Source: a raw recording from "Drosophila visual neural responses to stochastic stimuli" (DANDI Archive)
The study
The authors image neurons of the motion-detection circuit in the optic lobe of living fruit flies viewing visual stimuli. They alter ion channel expression in single cell types to ask how the timing of excitatory and inhibitory inputs affects the speed tuning of the direction-selective T4 (light edges) and T5 (dark edges) cells.

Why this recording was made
It is one of many across genotypes, including controls and CT1 synaptic block. This female overexpresses the potassium channel slowpoke in Tm3, an excitatory input to T4. The imaged cells are T4 and T5 with GCaMP6f (brighter when calcium rises), by two-photon microscopy at 930 nm. Left: fluorescence, fixed contrast. Right: dF/F against each pixel's 25th percentile in this clip, linear from -47.0% (black) to +461.2% (white). The clip covers 0-59.69 s, 195 frames, each averaging 4 raw frames (about 0.31 s at the stated 13 Hz; the header's 3 Hz is taken as an error). It is only raw frames 1-780 of 12762. Stimulus identity and times are not stored; scale and orientation are unknown. Stored frames seem motion-corrected, so black margins, edge signals and jumps may be artefacts; horizontal stripes or uniform flicker are probably stray stimulus light. The clip was not chosen for its content and may be uneventful.
Question for this movie: does T4/T5 calcium fluorescence change during the clip and, if so, where, when and for how long?

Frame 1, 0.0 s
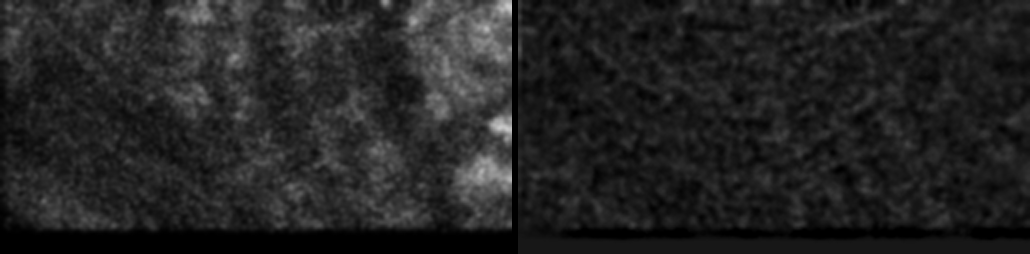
T4 and T5 cells are the fly's first strongly direction-selective neurons: T4 dendrites in the medulla compute the motion of light edges, T5 dendrites in the lobula that of dark edges, and both send axons to the lobula plate, where terminals sort into four layers by preferred direction. Each T4 cell combines spatially offset inputs, with cholinergic excitation from Mi1 and Tm3 and inhibition from cells such as Mi4, C3 and CT1, so the relative timing of these inputs shapes which speeds drive it. Here Tm3 carries extra slowpoke, a calcium-activated potassium channel that should speed repolarization and probably alters the time course of excitation to T4. T5 does not receive Tm3 input directly and so offers a partial internal comparison.

GCaMP6f reports calcium in T4 and T5 but not in Tm3, so any effect would be read downstream. At this moment the cells appear to be near resting calcium: dF/F is low and grainy everywhere, including the close-up, with no neurite or terminal standing out. The brighter patches in the raw fluorescence therefore probably mark dense, well-labelled neuropil or higher resting signal rather than a response. Which patches belong to T4 or T5, or to which layer, cannot be told from this frame.

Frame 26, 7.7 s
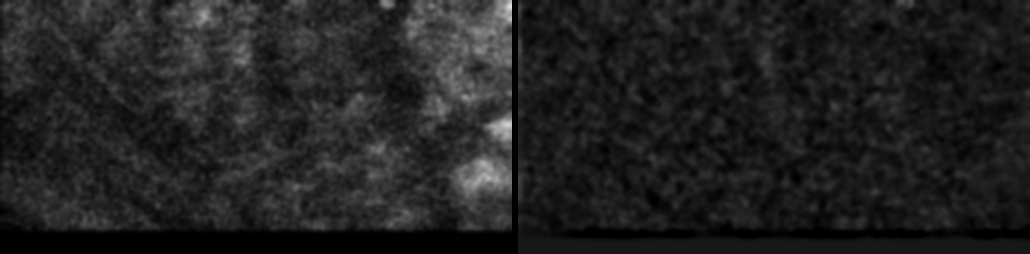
T4 and T5 cells show a brief, weak burst of activity in the first two seconds and then stay close to resting calcium to 7.7 s. Thin neurites in the dimmer neuropil light one after another: an oblique, nearly parallel group at 0.6 to 0.9 s, then a separate curved neurite that peaks at 1.5 s, roughly tripling its fluorescence before fading by about 2.2 s. They are probably T4/T5 axons or cell-body fibres.

A calcium rise is the likelier cause, because the fibres light in succession while the strongly labelled neuropil stays in register from 0.6 s on, and GCaMP6f can rise and largely decay within about a second. Some focal contribution cannot be excluded, since the tissue was displaced slightly in the first two frames and fibres stay faintly visible afterwards. No cluster of knobs responds with them. The onset of recording or of a stimulus could have driven the burst, but stimulus times are missing. Nothing here shows an effect of slowpoke in Tm3.

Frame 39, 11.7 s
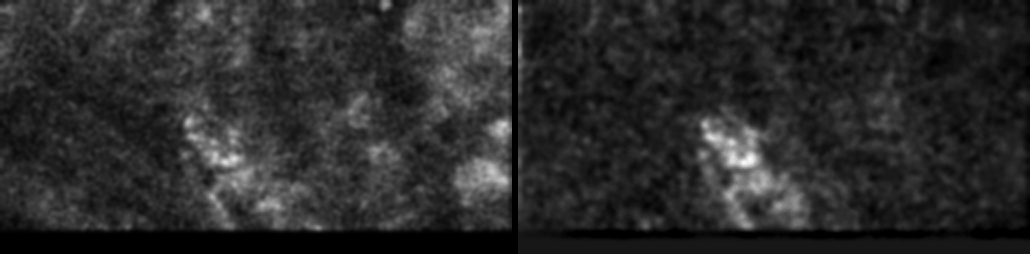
A local group of T4/T5 processes has now fired, the first strong calcium response in the clip. A few knobs near the far border rise weakly at about 9.8 to 10.5 s, to roughly twice their baseline, so the cells may already be receiving some drive. At 11.1 s a small cluster brightens at the edge of the imaged tissue, and by 11.7 s activity reaches deeper into the neuropil as a narrow, grainy band. Its inner end is brightest, rising several-fold, while the spot that lit first has already dimmed.

A bright front with a fading tail suggests sequential recruitment. T4 and T5 arrays are retinotopic, so an edge crossing the visual field would probably excite neighbouring columns in turn, and the grains may be individual terminals or dendritic branches. The strongly labelled neuropil elsewhere barely changes, which argues against stray stimulus light or a whole-field focus shift. Whether these are T4 or T5, and whether slowpoke in Tm3 shapes the timing, cannot be told without stimulus records and controls.

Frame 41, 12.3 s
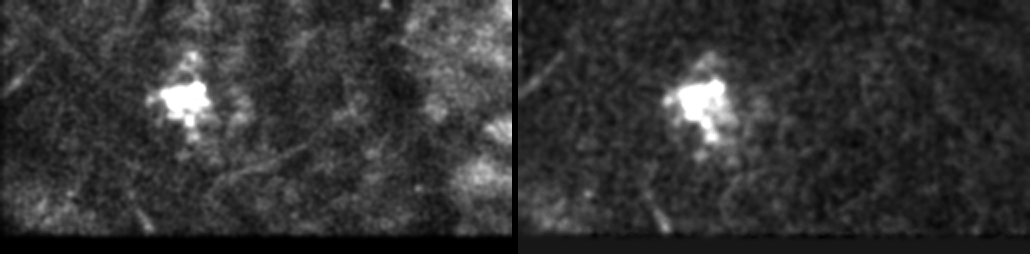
The active T4/T5 processes are now much more strongly excited, and the peak of activity has moved further into the neuropil. GCaMP6f rises in a compact, knobbly cluster within about 0.3 s and, by 12.3 s, its core exceeds the display's 461% ceiling, so its true peak is hidden. The band that lit earlier fades almost to background over the same 0.6 s. This continued advance fits neighbouring retinotopic columns being recruited in turn, with calcium clearing behind; the knobs may be terminal boutons or dendritic tips.

Thin straight neurites well away from the cluster also begin to light at 12.3 s. They rise in dF/F while the strongly labelled neuropil stays in register, so they are probably axons or cell-body fibres filling with calcium, rather than structures carried into view by tissue movement. A small change of depth cannot be excluded, but it would not explain so large a local rise. An effect of slowpoke in Tm3 still cannot be judged.

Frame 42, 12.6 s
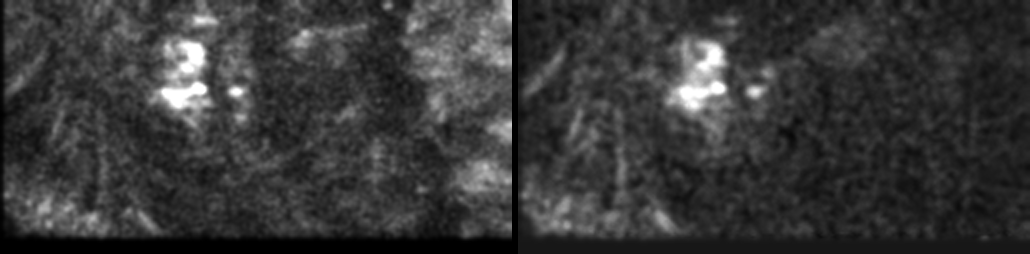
The T4/T5 processes remain strongly active, and more of each cell now appears to take part. Within about 0.3 s the compact cluster gives way to a hooked group of knobs farther along, a separate row of knobs beside it and a lone bouton-like spot to one side, several still at the display ceiling. These may be terminals or dendritic tips of different cells at different calcium levels, some just recruited and others already recovering.

Away from the cluster, a set of thin, steep fibres and the patch of tissue they run toward brighten together, the patch to about three times its resting fluorescence. They are perhaps axons and the dendritic layer that feeds them. Knobs trailing from the old cluster meanwhile drop from near the ceiling to almost background. The dense neuropil at the far side keeps its position, so falling calcium, with the front moving on to neighbouring columns, explains the change better than tissue sliding through the focal plane. A small depth change may still sharpen the drop. The same neuropil brightens faintly, by about a fifth, which could be a weak response or out-of-focus light.

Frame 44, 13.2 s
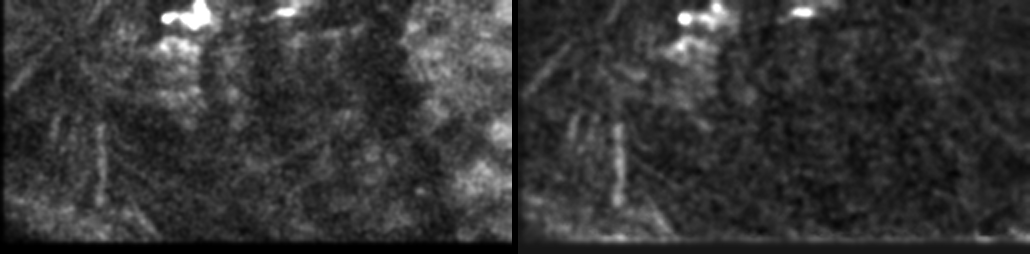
Calcium is clearing from the T4/T5 processes that fired at 12.6 s while others are recruited in sequence. The row of knobs and the lone bouton-like spot dim where they are, from near or at the ceiling to near background in about 0.6 s; the hooked group fades more gradually. Beyond it, a faint patch at the border of the imaged tissue brightens at 12.9 s and approaches the ceiling by 13.2 s, when a separate spot lights farther along that border. The front has therefore crossed the tissue in about 2 s.

The dense neuropil and the row of knobs keep their positions, so bulk sideways movement cannot explain this advance. A moving edge would probably excite retinotopic columns in turn, with GCaMP6f decaying behind it. The straight neurite away from the knobs now nears four times its baseline fluorescence, so it probably carries calcium too. The dense neuropil has brightened by up to about 30%, diffusely and without a moving front; a weak response or out-of-focus light could do this. The stimulus and any effect of slowpoke in Tm3 remain unknown.

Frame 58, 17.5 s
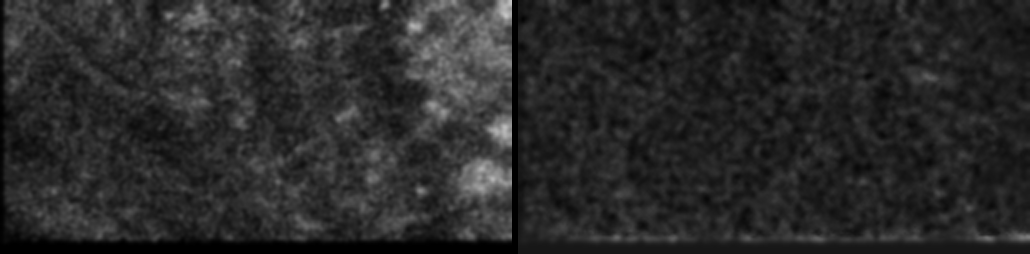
The T4/T5 processes have returned close to resting calcium, ending a response that lasted about 3 to 4 s in the knobs. The border knobs fall from near or above the display ceiling at 13.2 s to weak activity by 13.8 s, and dF/F there is close to background by 14.8 s. No new group lights up, so the advancing recruitment has either stopped or passed beyond the imaged area. The knobs stay dimly visible in place in raw fluorescence until about 15.4 s, so their early dimming is mainly falling calcium and GCaMP6f decay, not loss of focus.

The straight neurite fades more slowly, still at more than twice its baseline at 15.1 s and only faint by 16.9 s. Calcium probably clears more slowly there, or drive to these fibres lasts longer; a brief, small displacement near 14 s contributes little to a decline spread over 3 s. The dense neuropil also settles slowly, from about 30% above baseline at the peak to below 20%, so its faint rise outlasted the passing front. This decay cannot be attributed to slowpoke in Tm3 without controls and stimulus times.

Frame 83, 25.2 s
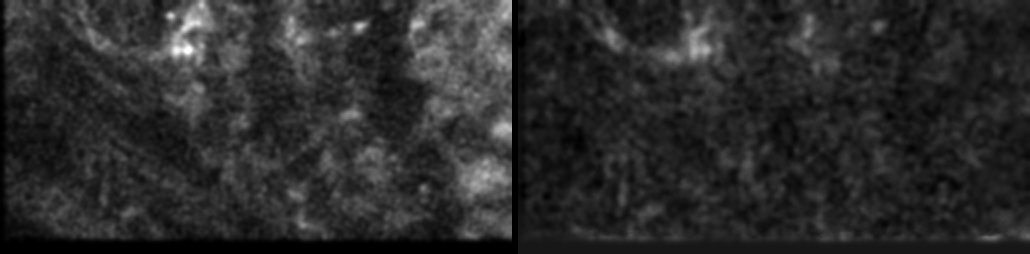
A second wave of calcium activity crosses the T4/T5 processes in the same direction as the first and along much the same band, after rest near baseline until at least 21.5 s. A curved neurite brightens faintly at 22.8 s, knobs at the border where the first wave entered follow at 23.1 s, and by 23.4 s that cluster reaches the display ceiling. Activity then moves inward, through a compact cluster at 24.0 s, to a knobby group near the opposite border at 24.9 to 25.2 s, with a smaller group beside it. Fewer sites respond strongly than in the first wave.

The fibres that light now are oblique and nearly parallel, not the steep ones of the first wave, and they light in turn, shifting in the direction the front travels. That order suggests axons of successive retinotopic columns carrying calcium, probably as a moving edge passes. Different fibres feeding much the same band could mean that two cell types, perhaps T4 and T5, took part in the two waves. The tissue shifts slightly near 24 to 25 s, too little to explain the advance. Two events about 12 s apart suggest a repeated stimulus but establish no rhythm, and slowpoke's influence remains untestable here.

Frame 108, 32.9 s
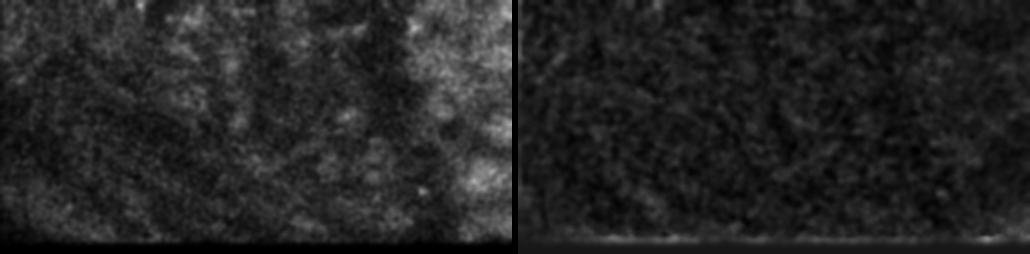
The T4/T5 processes have returned to resting calcium, ending the second wave about 4 s after it began, much like the first. The knobby group and its curved neurite, well above baseline at 25.2 s, keep only a weak residue by 26.5 s and are near background by 27.7 s; the smaller group beside them dims over the same period. The knobs remain dimly visible in place in raw fluorescence, so this is mainly calcium clearing from the cytosol and GCaMP6f decay rather than loss of focus.

No further group is clearly recruited up to 32.9 s, so the excitation probably ended or moved outside this plane. Faint streaks along neurites from 30.5 s coincide with a bright strip at the image margin and so probably reflect a small tissue shift rather than activity. The similar durations fit a repeated stimulus, but cannot reveal whether slowpoke in Tm3 alters them.

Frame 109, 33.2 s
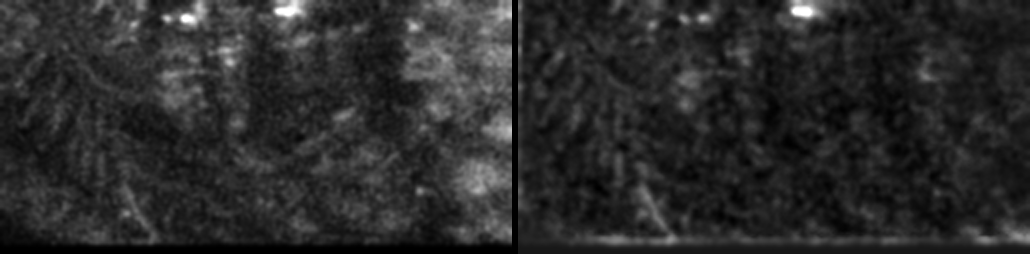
A third calcium response has begun in the T4/T5 processes, about 10 s after the second, and it starts at the border where the first two waves finished. Within 0.3 s bouton-like spots along that border light, one to the display ceiling, while a neighbouring pair, already bright in raw fluorescence, rises modestly over its baseline. If these knobs are the first of a new sequence, the stimulus is now entering from the opposite side of this retinotopic map.

Thin parallel fibres, a straight oblique neurite and scattered knobs also become visible in separate regions, most with small dF/F rises. Tissue movement is an unlikely cause, because the dense neuropil stays in register across this step. Their steep course matches the fibres of the first wave, not the oblique group of the second, so they are probably the same axons or cell-body fibres starting to fill with calcium. A small change of depth cannot be excluded. Whether activity spreads inward from the border or fades in place should test this reading.

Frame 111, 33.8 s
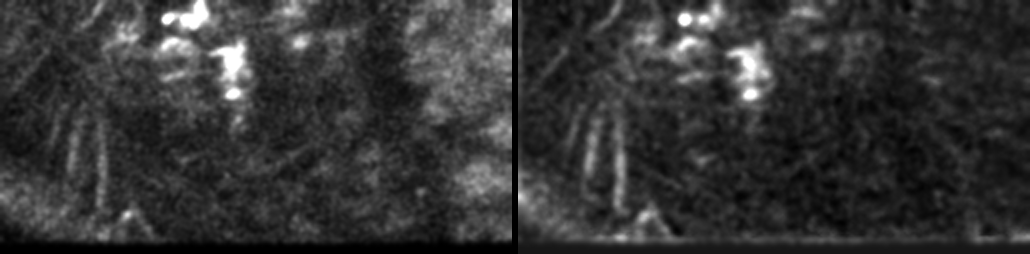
The third calcium response is now strong and moving inward through the T4/T5 processes, in the opposite direction to the first two waves. Within 0.3 s GCaMP6f jumps in several neighbouring knobs, and a hooked cluster deeper in the neuropil reaches the display ceiling. By 33.8 s that cluster extends further inward with a new bouton-like spot, while the separate border group that lit first fades and a thin streak beside the cluster dims. Activity spreading inward as early sites decay fits successive retinotopic columns being excited, probably by an edge whose direction has reversed.

Some border knobs are shared with the first wave, but the hooked cluster lies to one side of the band that wave used, so a partly different set of terminals is responding. The steep parallel fibres brighten strongly alongside it, the straight one past three times baseline, and so does the patch they run toward, as in the first wave; most probably carry calcium. The dense neuropil stays in register and rises only faintly, by about 15 to 20%. Whether slowpoke in Tm3 shapes any of this remains unknown.

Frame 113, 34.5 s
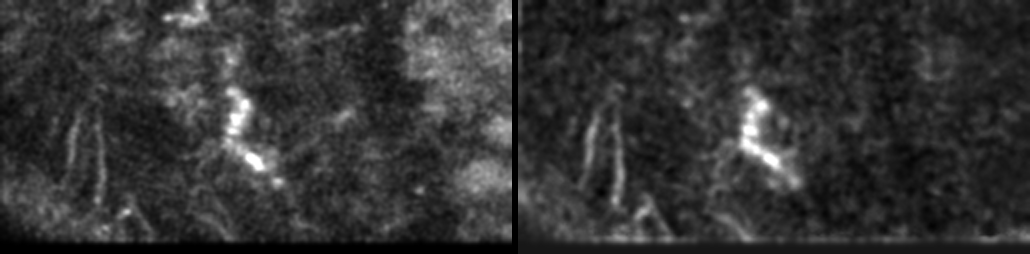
The third wave is still moving inward through the T4/T5 processes, against the direction of the first two, with calcium clearing behind it. The bouton-like spot that led the wave at 33.8 s stays in place and remains at the display ceiling at 34.2 s, while weakly lit tissue just ahead joins it as a chain of knobs. By 34.5 s that spot has dimmed and a beaded oblique process farther in has become active. The hooked cluster and border group behind fall toward background, though both remain faintly visible in raw fluorescence.

Because individual sites brighten and fade in fixed positions, this is sequential recruitment, not one structure drifting. A moving edge exciting neighbouring retinotopic columns is the likeliest cause. The chain runs parallel to the band of the earlier waves but beside it, overlapping only in part. In the lobula plate, T4 and T5 terminals with opposite preferred directions lie in neighbouring layers (PMC5582866), so two such layers would give this arrangement; the beads would then be terminal varicosities. Slowpoke's contribution remains untestable here.

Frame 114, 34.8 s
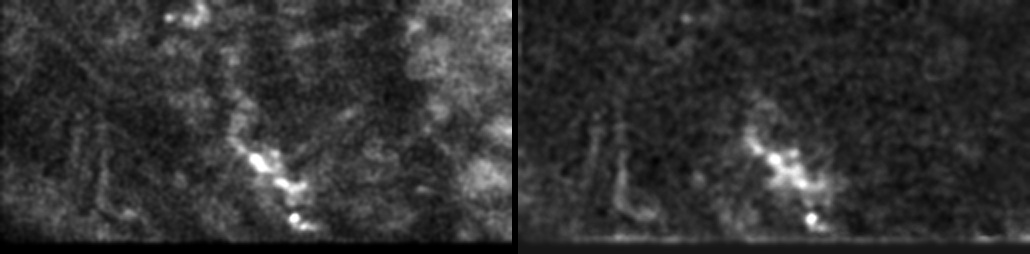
The third wave has crossed most of the imaged T4/T5 processes and is reaching the border where the first two waves began. In 0.3 s the chain of knobs that was at the ceiling falls to a faint trace. The bright varicosity at the start of the oblique process stays active in almost the same place, while the weakly lit spot beyond it brightens into a branched group. Calcium is therefore rising at the leading sites as it clears behind them, as expected if an edge is exciting successive retinotopic columns.

A lone bouton-like spot near the border also lights, separated from the branched group by dimmer tissue. It may belong to another cell, or its connection may lie out of plane. This wave runs from border to border like the earlier ones but the other way, which favours a stimulus that alternates direction over a fixed spread of excitation through the tissue.

The parallel fibres dim as the front nears its end and one shows a hooked end. Falling calcium in axons at slightly different depths could explain this; a small focal change may add to it.

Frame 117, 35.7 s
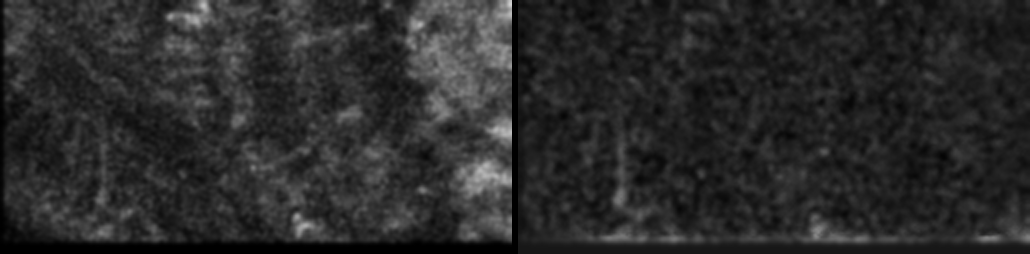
The third wave has reached the border opposite its start and is ending as calcium clears from the T4/T5 processes. At 35.1 s the bouton-like spot near that border is still at the display ceiling and the weakly lit tissue beside it has joined it, so the spot is probably one of a close group of boutons. The branched group behind has already dimmed. No new site lights up afterward, and by 35.7 s only a weak residue remains at the border, so the excitation has probably left the imaged area or stopped.

The border knobs stay visible in place in raw fluorescence as they dim, which points to falling calcium and GCaMP6f decay more than defocus. The front crossed in about 2 s, as fast as the first wave but in the opposite direction, consistent with an edge of similar speed moving the other way, though not proof of one. The straight neurite outlasts the knobs, as it did after the first wave, so slow clearance or longer drive is probably a property of these fibres.

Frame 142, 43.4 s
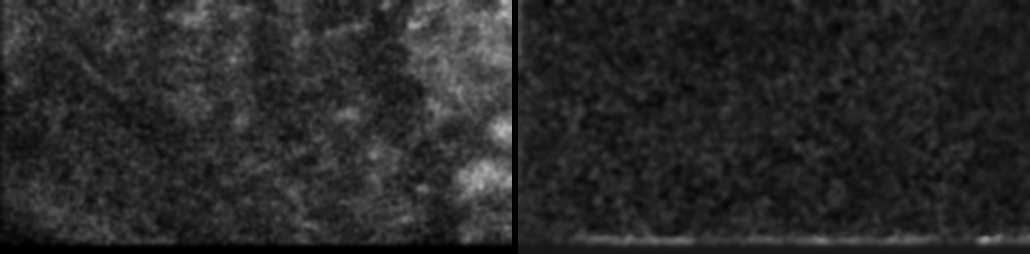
The T4/T5 processes return to resting calcium, after a second, smaller burst in a few of them. The border boutons lose their last residue by 36.9 s, about 4 s after the third wave began. At 36.6 s knobs at the border where that wave entered brighten again, and from 36.9 s one small bouton-like spot away from the wave's path rises to about three times its baseline, stays high until 38 s and is gone by about 40.6 s.

The steep neurites stay raised meanwhile, a neighbour of the straight one being clearest at 37.5 to 39.1 s, and leave only a trace later. The spot and fibres brighten while the dense neuropil keeps its position, so this is probably late activity in a few cells rather than a structure passing through focus. It does not travel, so an edge sweeping this map is an unlikely cause; a different feature of the stimulus is possible.

From about 41 s the knobs and fibres are quiet. The three waves began roughly 10 to 12 s apart, which supports a repeated stimulus; if so, another should begin near 44 to 45 s. Slowpoke's effect still cannot be isolated.

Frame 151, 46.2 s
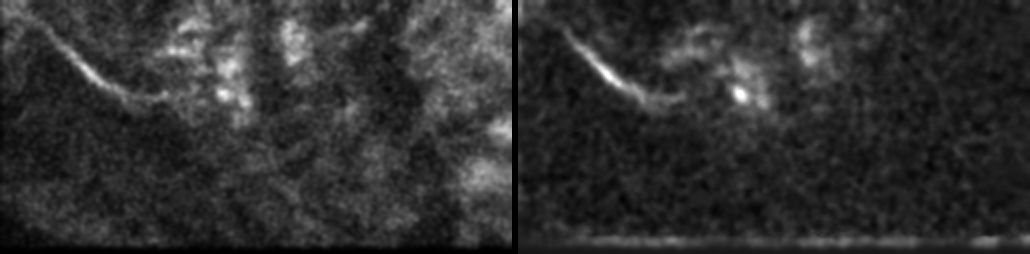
A fourth calcium response has begun in the T4/T5 processes, about 12 s after the third began and close to when I expected it. Rest lasts until 45.2 s; at 45.5 s knobs near the border where the third wave entered rise, and at 45.8 s one nears the display ceiling. By 46.2 s activity has moved inward to a new knob, and a separate group beside it has lit. The front therefore runs the same way as in the third wave, opposite to the first two. The dense neuropil stays in place and steady, so this is local recruitment. Onsets 10 to 12 s apart, with two sweeps each way, make a repeated moving stimulus of alternating direction likely.

A curved neurite rises strongly and bends toward the active cluster, where a similar neurite lit briefly at 1.5 s. The steep fibres of the first and third waves stay dark. The second wave also lit oblique fibres of this kind, so it and this wave may share a cell type, perhaps T4 or perhaps T5, that differs from the one feeding the other two. Calcium rising along axons explains this better than focus, since the tissue barely moves. Slowpoke's effect still cannot be isolated.

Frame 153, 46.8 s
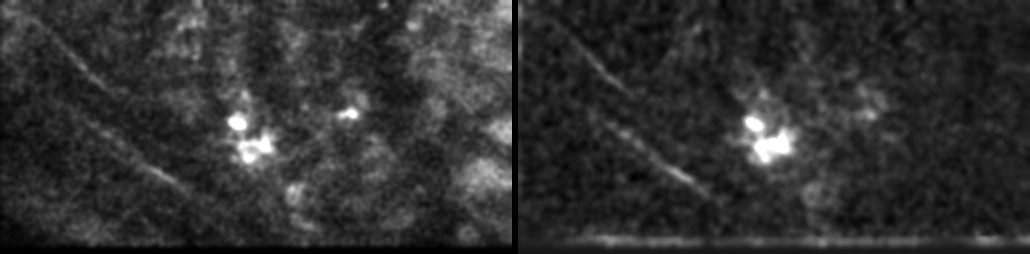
Calcium in the T4/T5 processes is climbing steeply as the fourth wave moves inward. The knob that led at 46.2 s gives way by 46.5 s to another farther in, plus a forked group beside it; by 46.8 s both stay in place and exceed the display ceiling, while the border groups fall to near background. A faint spot farther ahead also starts to rise, perhaps the next site. Dense neuropil holds steady, so this fits successive retinotopic columns being excited, in the same order and near the same band as in the third wave.

The curved neurite loses its bend toward the cluster and dims as the cluster peaks, while a roughly parallel neurite lights farther along the wave's direction. In the second wave the oblique fibres also lit in the direction of travel, which was then the reverse. Fibres that follow the front whichever way it runs are probably axons of neighbouring columns filling with calcium in turn; a focal shift would not reverse with the wave. A spot well to one side reaches nearly four times its baseline, so a second, smaller group of processes is active in parallel.

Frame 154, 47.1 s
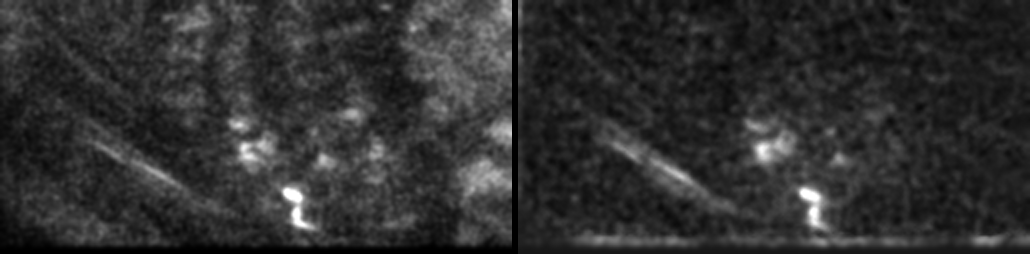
Calcium in the T4/T5 processes has jumped to the next site, so the fourth wave is now near the border where the third wave ended and the first two began. The faint spot ahead of the front at 46.8 s was indeed next: by 47.1 s it and a short, bent process running from it to the border exceed or approach the display ceiling. The forked group and its knob dim sharply but remain recognizable in place. Tissue between the two sites stays dark, so discrete terminals or branches, probably of different retinotopic columns, are being recruited rather than one continuous process filling.

The neurites follow the same order: the first is almost lost while the parallel one brightens, lengthens and resolves into at least two strands. This favours axons of successive columns carrying calcium in turn, and the dense neuropil's steady position gives no sign of a shift that would do the same. The knob's oval profile shrinks to a thin streak as it dims, which a small depth change or uneven clearing within it could produce. Slowpoke's effect still cannot be isolated.

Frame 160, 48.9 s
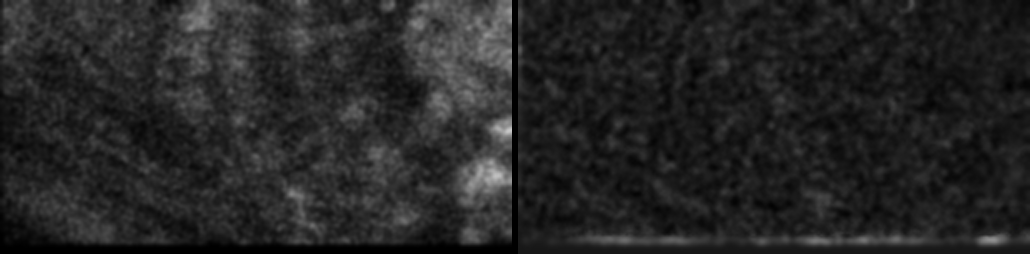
The fourth wave ends as calcium clears from its last recruited T4/T5 processes. The oval knob and bent process near the border stay close to the display ceiling at 47.4 s, when a small bouton-like spot beside them joins modestly. All then drop sharply by 47.7 s and are near background by 48.3 s. Both keep their shape and place through the steepest fall, and a thin outline of the bent process persists in raw fluorescence, so most of the loss is probably falling calcium and GCaMP6f decay; its slight return at 48.6 s coincides with a small tissue displacement.

The oblique neurites dim alongside the knobs, unlike the steep ones, which outlasted the knobs for seconds after the first and third waves. The two sets of fibres therefore seem to differ in how long their calcium stays raised as well as in course, as two cell types might. The front crossed the tissue in about 2 s, and the response lasted about 3 s, slightly shorter than before, but slowpoke's influence cannot be read from that.

